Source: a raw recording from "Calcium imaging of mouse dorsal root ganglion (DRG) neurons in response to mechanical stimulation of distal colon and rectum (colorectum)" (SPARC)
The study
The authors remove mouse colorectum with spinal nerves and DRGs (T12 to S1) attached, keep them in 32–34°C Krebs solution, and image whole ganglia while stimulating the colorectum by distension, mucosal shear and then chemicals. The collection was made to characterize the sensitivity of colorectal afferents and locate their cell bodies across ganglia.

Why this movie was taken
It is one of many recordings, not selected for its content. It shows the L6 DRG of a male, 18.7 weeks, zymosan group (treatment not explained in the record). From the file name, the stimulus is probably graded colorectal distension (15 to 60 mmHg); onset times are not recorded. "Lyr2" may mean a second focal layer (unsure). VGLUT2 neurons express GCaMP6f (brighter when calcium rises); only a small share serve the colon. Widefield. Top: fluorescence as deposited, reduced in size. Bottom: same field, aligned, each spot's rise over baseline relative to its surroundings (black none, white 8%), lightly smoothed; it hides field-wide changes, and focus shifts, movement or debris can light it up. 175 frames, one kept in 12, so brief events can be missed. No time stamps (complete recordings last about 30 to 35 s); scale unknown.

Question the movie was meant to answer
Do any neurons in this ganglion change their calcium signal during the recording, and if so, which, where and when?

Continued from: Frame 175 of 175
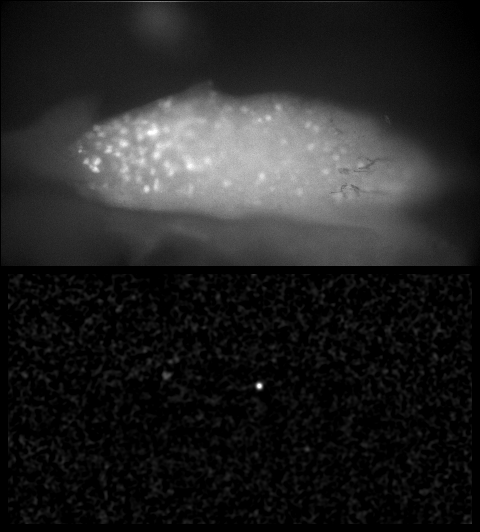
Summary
In this L6 ganglion, spikes from peripheral endings can invade sensory somata and open calcium channels, which GCaMP6f reports. Times assume a 30 to 35 s recording.

Four mid-ganglion neurons were already raised at frame 1. One loaded to about 14 to 16% over its surroundings by frame 10 and cleared mostly by frame 35. A second strong neuron rose from frame 39 to about 15% near frame 58, fell to 6 to 7% by frame 108, rose again to 14% by frame 119 and was still about 4 to 5% raised at the end. A third rose from frame 62 to about 18% at frame 69, sank to about 8.5% by frame 127, jumped back to about 14% by frame 130 and stayed there. A fringed cluster soma was active to about frame 80, from about frame 121 to 157, and again from frame 163.

Two weaker neurons behaved differently. A mid-ganglion soma beside the third strong cell fired brief transients, and an isolated sparse-end soma stayed on for longer spells. They turned on together at about frames 36, 68, 100 and 132, 32 frames (about 6 s) apart, each time as the whole ganglion shifted slightly. The ganglion shifted again about 24 to 25 frames (4 to 5 s) after each of these onsets.

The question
Yes, individual neurons change their calcium signal. Three mid-ganglion neurons are convincing, with unclipped rises of 14 to 18% and separate time courses. The brief soma (4 to 8%, at frames 36, 49, 53, 66 to 69, 100 and 132) and the sparse-end soma (2 to 6%, weakening over successive spells) are probable, as are the cluster somata. Faint or diffuse patches are not established.

Stimulus times are not recorded, but the regular onsets and tissue shifts probably mark four distension steps at about frames 36 to 61, 68 to 93, 100 to 124 and 132 to 157. Earlier work on this preparation used four pressures in 5-s steps (PMC6513768). In another distension recording of this ganglion, somata at the same two positions follow a schedule with the same 32-frame spacing, the brief soma's position for all four steps and the sparse-end one for the last three. Those two are the best candidates for colonic afferents. Movement coinciding with the steps may add to their weak signals here. The first and second strong neurons show no clear signal in that recording, and the third only a brief one, so their firing may be spontaneous; a different focal layer could also hide them. Sampling one frame in 12 hides brief events.

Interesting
1. The mid-ganglion neuron that follows the steps fires only briefly at each onset here, apart from two extra bursts in the first step, yet holds plateaus in the other distension recording. Its adaptation may have changed between runs, for example through the colon's compliance, or the two focal layers may sample different overlapping cells. I am fairly confident of the timing, not the cause. Repeated distensions at one focus with pressure recorded would test it.

2. Two strong neurons each rise twice, about 65 to 70 frames (11 to 14 s) apart, without following every step. The third strong neuron's rises begin within about 4 frames of the tissue shifts at frames 61 and 124, so collapse or emptying of the colon could trigger it, or it may fire intermittently on its own. I have low confidence in any trigger. Unstimulated recordings would show the spontaneous rate.

3. The strongest responses lie outside the dense, bright cluster, and include cells not tied to the steps. High resting fluorescence and overlapping light might mask fractional rises in the cluster. In other L6 ganglia, only high-threshold muscular afferents were clustered, toward the caudal end (PMC6513768). Retrograde tracing from the colon and optical sectioning would test whether position means anything here.

